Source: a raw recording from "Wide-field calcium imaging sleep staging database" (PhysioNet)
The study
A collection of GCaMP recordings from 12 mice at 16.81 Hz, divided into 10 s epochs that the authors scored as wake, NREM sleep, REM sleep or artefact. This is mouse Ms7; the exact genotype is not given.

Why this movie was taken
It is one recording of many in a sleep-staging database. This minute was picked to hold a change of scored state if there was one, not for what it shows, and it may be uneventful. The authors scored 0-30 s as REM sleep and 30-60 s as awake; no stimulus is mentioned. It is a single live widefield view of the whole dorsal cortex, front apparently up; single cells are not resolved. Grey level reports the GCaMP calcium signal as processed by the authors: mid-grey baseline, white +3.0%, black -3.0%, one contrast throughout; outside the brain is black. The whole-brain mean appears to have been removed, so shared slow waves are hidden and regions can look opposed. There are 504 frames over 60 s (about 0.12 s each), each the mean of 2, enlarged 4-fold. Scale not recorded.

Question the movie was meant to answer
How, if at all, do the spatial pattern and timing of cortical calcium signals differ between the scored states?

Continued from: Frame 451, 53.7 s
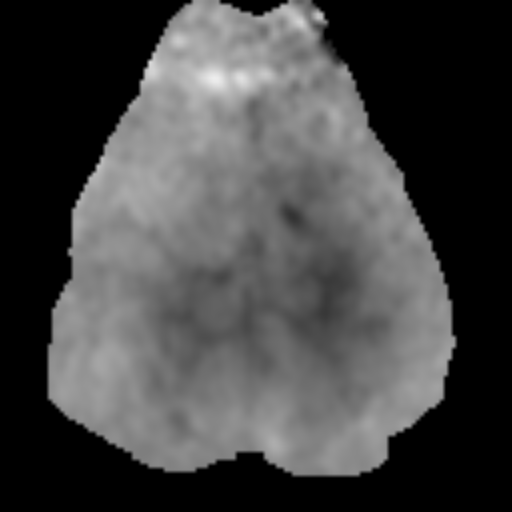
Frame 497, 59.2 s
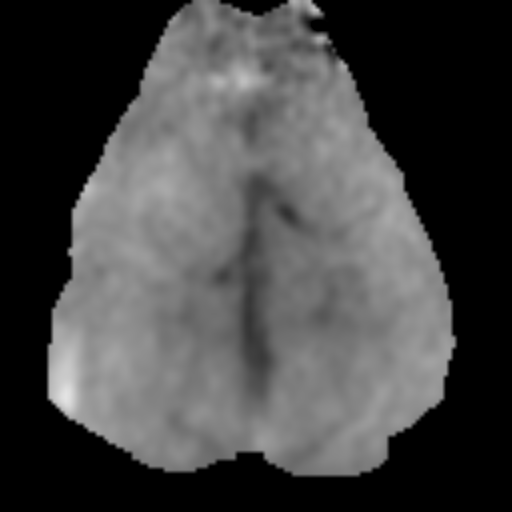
The parietal and somatosensory cortex completes most of a third low episode in scored wake, the longest so far. Both hemispheres are deepest around 54-55 s, ease only slightly, and remain low through 58.2 s. They then recover in two stages: about 0.4% within 0.3 s, and the rest by 59.2 s, leaving faint vessel traces. Sustained blood-volume increase with undercorrected absorption, or prolonged loss of shared drive, could explain the plateau, which a single brief movement cannot. The abrupt first stage is different: the olfactory-frontal veins, bright with the presumed confluence throughout, collapse in the same 0.3 s and one branch turns dark, so brain movement or a shared signal split by mean removal probably contributes.

The sagittal sinus begins darkening in its middle by 58.2 s and is dark along most of its length by 59.2 s. One posterolateral edge brightens from 58.5 s, peaks near 59.0 s and is already fading. This repeats the earlier endings, supporting a vascular rebound with brain movement. The oblique vessel visibly joins the sinus again, restoring my bridging-vein identification.

Across this minute, parietal-high episodes dominate REM and early wake, while parietal-low episodes appear only from about 41 s. The regional shift therefore lags the scored boundary, and its neural share remains unresolved.

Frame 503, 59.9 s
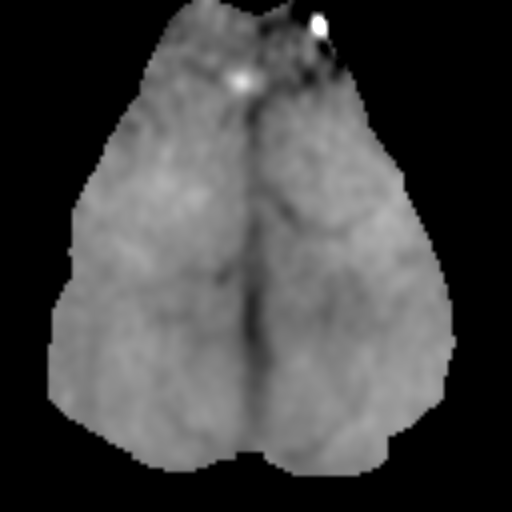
The sagittal sinus holds and extends its dark phase as the recording ends, still in scored wake. Its anterior gap begins filling at 59.3 s, and the vessel is dark along nearly its whole length by 59.9 s, deepest beside parietal cortex. The oblique vessel stays joined to it and shows more of its lateral course, further supporting a bridging vein. A blood-volume rebound suits this steady part.

The olfactory-frontal veins change too fast for that alone. One branch darkens from 59.4 s, while the signal just across the midline vanishes, returns, vanishes and exceeds +3% at 59.8 s. Such opposed flicker favours brain movement. The posterolateral edge fades by 59.5 s while the sinus stays dark, as at 52.7 s, so the two share an onset more than a time course.

The parietal cortex dips slightly around 59.4-59.5 s, then eases, so its recovery is uneven. Frontal-motor and anterior somatosensory cortex sits weakly higher in both hemispheres, possibly from waking sensorimotor drive, but mean removal or blood could produce this.

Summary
The dorsal cortex balances activity among its areas through thalamic, callosal and neuromodulatory drive, and GCaMP reports that balance relative to the removed brain mean. In scored REM, parietal-retrosplenial cortex was relatively raised in both hemispheres, peaking at 10.5 s and lapsing three times (about 7, 15-17 and 22.5-25.5 s). It rose and fell in place, both sides together, without a visible travelling wave. Visual cortex slid from above to below baseline between about 9 and 18 s. The parietal bias crossed the 30 s boundary unchanged, faded from 39.4 s, and gave way to three episodes below baseline: about 41-46 s, 47.5-52.7 s and 53-59 s.

A second system, probably the olfactory-frontal veins and sagittal sinus, brightened as a T during all three REM lapses (7, 15-17 and 22-27 s) and again in wake (43.4, 51.2 s). The sinus darkened at 36-39 s and around the end of each parietal-low episode. Branching vessels followed the parietal changes in both directions, so blood and brain movement probably contribute, and the neural share is unresolved.

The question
Partly. The spatial pattern differed between early and late parts of the minute: parietal-retrosplenial cortex was mostly relatively high in scored REM (10.5, 20.3, 27.2 s) and repeatedly low in later wake (42.2, 50.8, 54.6 s). Nothing switched at 30 s. Timing did not separate the states clearly: both showed episodes lasting seconds, fast frontal venous flicker and the T, although abrupt venous jumps and parietal swings were larger in later wake. Nor is the low pattern a mark of waking: another recording of this mouse shows it, with a bright sinus, in scored NREM, and there the frontal veins are dark in REM. One transition, with the mean removed and probable vascular and movement signals, cannot show that sleep state caused the difference or that it was neural.

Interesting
The parietal bias outlasted scored REM by about 10 s. It also outlasted it by roughly 7-10 s in another recording of this mouse and in one of a second mouse. Waking may begin quietly, with movement or neuromodulatory change coming later, or the 10 s scoring may be imprecise. The lag is clear here, its cause is not. EEG, EMG and pupil recordings aligned across many transitions would test it.

Vessel-like lines darkened most during parietal-low episodes (50.8 s), as the sinus brightened. Locomotion can raise blood volume in cortical vessels after first lowering it in large veins beside the sinus [PMC11931294], so blood absorption left by imperfect haemoglobin correction could give both signs. I am fairly confident that blood contributes, but not how much. Simultaneous reflectance imaging, a GFP-only mouse and running or whisking records would test it.

The T and sinus mirrored parietal cortex without visible delay in both states, even within fractions of a second. Besides pressure pulses or brain movement, subtracting a shared cortical signal would make vessels without neurons appear to do the opposite. The mirroring is clear for most events, though not when the sinus darkened late, but the mechanism is a guess. Recordings with the mean left in, motion tracking and venous flow imaging could separate these.

